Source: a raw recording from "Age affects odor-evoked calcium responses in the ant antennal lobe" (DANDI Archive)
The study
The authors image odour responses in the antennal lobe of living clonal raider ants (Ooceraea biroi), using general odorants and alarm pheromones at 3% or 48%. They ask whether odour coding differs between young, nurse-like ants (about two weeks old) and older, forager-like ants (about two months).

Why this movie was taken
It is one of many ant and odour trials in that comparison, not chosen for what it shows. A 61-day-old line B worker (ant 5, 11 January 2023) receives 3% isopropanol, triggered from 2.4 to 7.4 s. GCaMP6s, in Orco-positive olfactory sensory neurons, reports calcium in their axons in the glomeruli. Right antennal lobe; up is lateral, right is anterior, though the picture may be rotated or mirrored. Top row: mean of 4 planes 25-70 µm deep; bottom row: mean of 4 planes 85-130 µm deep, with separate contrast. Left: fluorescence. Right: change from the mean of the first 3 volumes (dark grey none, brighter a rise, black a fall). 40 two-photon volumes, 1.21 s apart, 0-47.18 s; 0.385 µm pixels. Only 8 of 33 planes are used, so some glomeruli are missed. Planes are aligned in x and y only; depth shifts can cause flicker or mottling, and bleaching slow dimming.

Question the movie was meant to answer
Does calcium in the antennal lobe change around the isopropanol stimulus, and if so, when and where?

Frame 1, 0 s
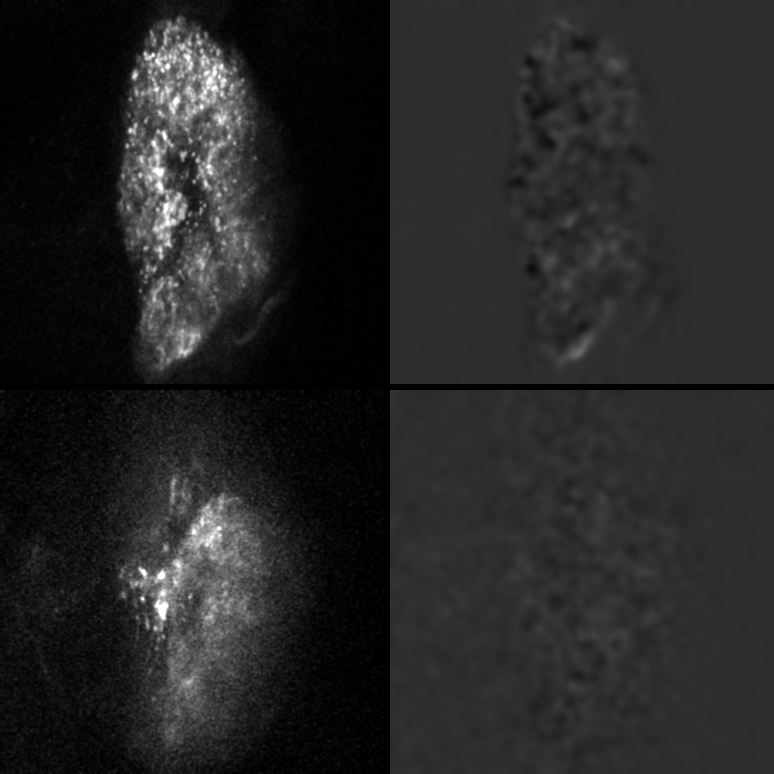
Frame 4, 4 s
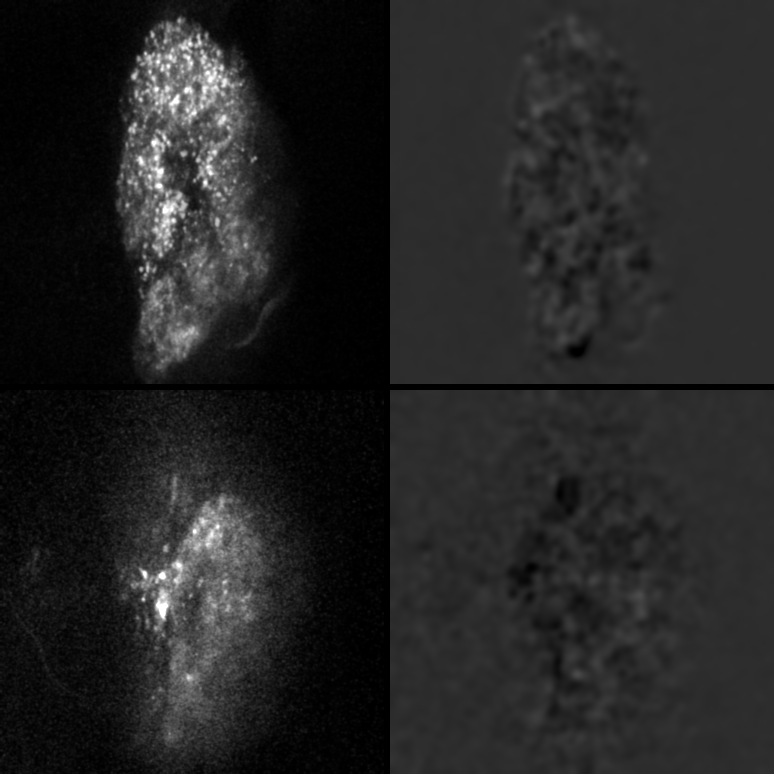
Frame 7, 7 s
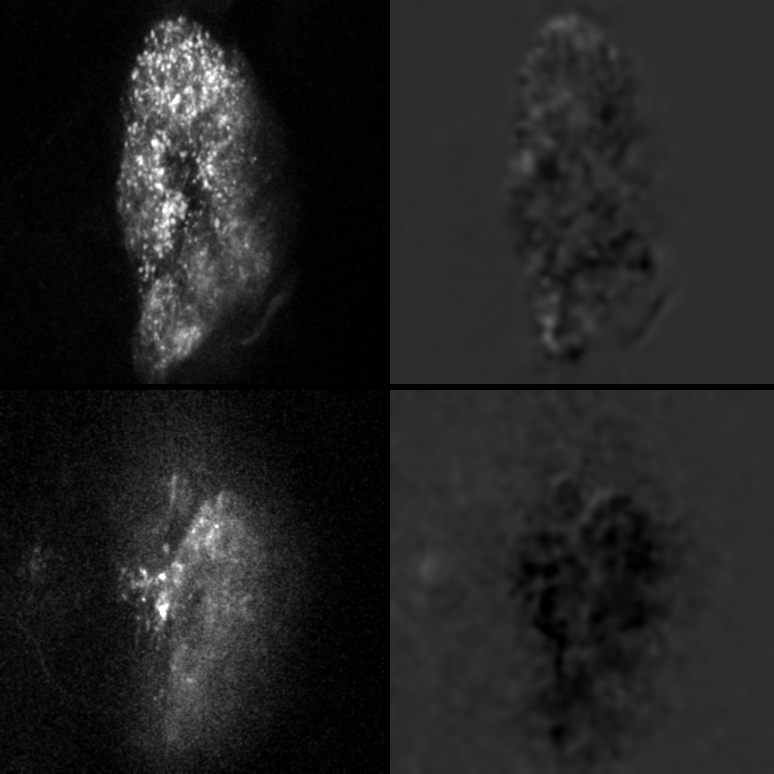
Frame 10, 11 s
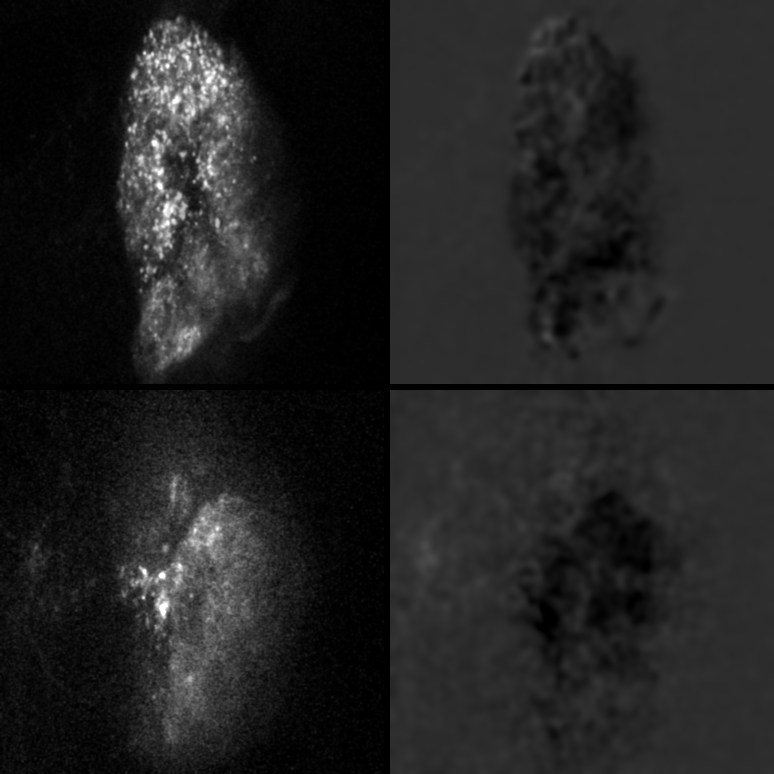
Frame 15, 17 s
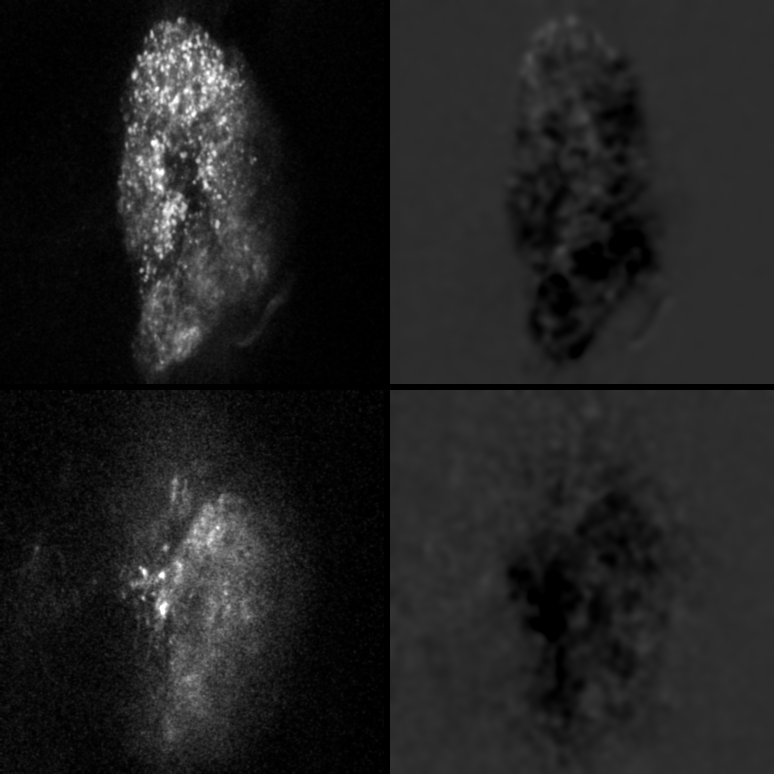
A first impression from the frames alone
Branches outside the antennal lobe show the clearest stimulus-timed calcium rise. Seen: faint branches away from the neuropil brighten at 6-7 s, stay about 40-55% above rest to 11 s, and return to baseline by 16-17 s, while the deep lobe falls, partly recovers and falls again. The two time courses differ, so one shared depth shift does not explain both. Earlier notes record rises in similar places in other recordings of the study. Established: GCaMP6s reports calcium and decays over seconds after strong activity. Inference: these may be Orco-positive axons with a target outside the sampled glomeruli, or other neurons expressing the indicator, driven by odour, airflow or arousal. The background describes only axons in glomeruli.

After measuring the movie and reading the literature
Beaded fibres outside ant antennal lobe brighten
Beaded fibres outside the ant's smell centre brighten around an odour puff in 4 of 6 recordings, one from each of four ants (weakly and late in the ant of this movie, strongly in three others), but which cells they are and whether smell itself drives them is untested.

Two things could not be tested: whether blank air gives the same response, and what the fibres are. Everything about cause below is inference.

The ant's antennal lobe is filled with sensory axons carrying the calcium indicator. The reader noticed fainter branches beside the deep lobe that brighten around the isopropanol puff.

In the main movie they do. The main spot gains roughly 40-55% from frame 7 to 13 and is back by about 16 s. With pixels chosen on alternate frames and tested between, the gain is 55%; the highest of sixteen late windows is 45%. So it is modest, and late: secure from about 7 s, near the trigger's end. At 6 s, the claimed onset, the branch region stops matching its earlier picture, and the deep lobe's pattern shifts and stays shifted. Movement or a depth step accompanies the event, and plane averaging could turn it into apparent brightening. It probably does not explain all: the branches return while the lobe step persists, and lobe image components do not predict the rise. The same ant's other two trials show nothing above an empty region.

The stronger evidence comes from 3 of 3 other ants. Beaded fibres posterior to the lobe are quiet at 3.6 s and bright at 4.8 s. Held-out gains are 0.95, 0.79 and 4.25; the highest late values are 0.22, 0.30 and 0.18. Bright landmarks nearby stay level in the two 3% ants, and in the 48% ant a star-shaped process rises several-fold and decays over about ten seconds. Against this, the lobe's pattern also changes at stimulus time in all three, and one smooth fibre in the same area fluctuated. Lobe changes do not predict the branch rise there, and in one ant a larger later change brings none. I hold calcium as likely in those ants and as somewhat more likely than not in the main movie.

The fibres could be Orco-positive sensory axons with a second target, as mosquitoes have, or other neurons expressing the reporter off target; a marker-retaining orco-QF2 mosquito line labelled spurious central cells. Odour, air switching, vibration and arousal all fit the shared onset. I favour off-target or non-olfactory neurons.

In the parts I read, the source paper reports the whole lobe and six glomeruli and does not mention these fibres; figures were unavailable and its methods predecessor could not be opened. Fibres outside the lobe are known from mosquito Orco lines; what remains new is their stimulus-timed brightening in this ant, in 4 of 6 movies. The deciding tests are the paraffin-oil trials, all 33 planes, and tracing.

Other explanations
Identity, if calcium: 
(1) Orco-positive sensory axons with a target outside the lobe, odour-driven: about 20%. For: such fibres exist in mosquitoes; the largest gain is in the one 48% movie. Against: 0 of 2 repeats in the main ant; one 48% ant, different view; no tracing. 
(2) Central or other neurons carrying the reporter off target, driven by air switching, vibration, arousal or indirectly by odour: about 60%. For: beaded shapes, round body-like spots nearby, shared onset volume in 3 of 3 other ants, variable strength. A separate bead cluster in 34659 and 46275 is higher in frame 1, rises again at frame 5 and ends near -70%, perhaps active at recording start; bleaching or depth could contribute. Against: no marker, no blank air. The remainder is unknown. 
(3) Depth shift or local brain movement, alone: about 35-40% in the main movie, about 10% in the others. For: the frame 6 mismatch and lasting lobe step in the main movie; stimulus-timed lobe pattern changes in the others. Against: branches return while the step persists; level landmarks and lobe-based prediction above. 
(4) Noise or selection: unlikely in 3 of 3 other ants; not excluded in the main ant's two other trials. One contrary hint there: 47793 has lobe-corrected z of 3.1, 4.0, 2.9 in held-out frames 6, 8, 10, so a weak response is possible. 
(5) Scattered lobe light: unlikely in the main movie, where the deep lobe falls 11-14% as branches rise; in 46275 the deep lobe rises only 8%.

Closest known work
NEAREST, opened by passages: PMC5063964. Orco-QF2 in Anopheles shows Orco-positive neurons of the labella reaching the suboesophageal zone. Same: Orco-driven QF2 fibres outside the lobe. Different: mosquito, anatomy, mouthpart origin known, no calcium in those fibres. 
PMC11917485, opened by passages: Aedes orco-QF2 fibres also reach the suboesophageal zone, and lines retaining 3xP3 markers gave spurious fluorescence in several central cell types, removed by excision. Same: QF2/QUAS and a precedent for off-target labelling. Different: mosquito knock-in, a 3xP3 rather than ie1 marker, no calcium in such fibres. 
Not opened, abstracts only: PMC2603598, airflow-driven calcium in Drosophila mushroom-body neurons; PMC9917304, pan-neuronal GCaMP in honey bee recording beyond the lobe. 
PMC13733831: opened, keyword search without match, only 2,027 characters available. 
LEFT AS NEW: stimulus-timed brightening of labelled fibres outside the lobe in the clonal raider ant Orco line. Labelling outside the lobe is itself not new in insects.

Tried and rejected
A brightest-decile mask understated 34692 (+0.07), because static round bodies dominated it; replaced by held-out-frame masks. Its 'far' traces were plotted column by column by mistake and ignored. The 12-fold figure for 46275 after subtracting surround was discarded: the remaining baseline is near zero. Empty regions give 0.16-0.38 by the same selection, so gains of 0.2-0.3 were not counted as repeats. The branch-region shift estimate cannot separate displacement from a change in which branches are bright: 46275 also gives -3 px as new processes light up. No dose effect claimed (one 48% ant). 
Processing of the movie: averaging four planes 15 µm apart, with alignment in x and y driven by the bright lobe, could create or hide a rise when fibres move in depth; it could have produced part of the main movie's event. It is a poor account of a several-fold gain with smooth decay in 46275. The right-hand change panels were not used for measurement; values come from the fluorescence panels with gamma undone, at 8 bits, so fold changes are approximate.

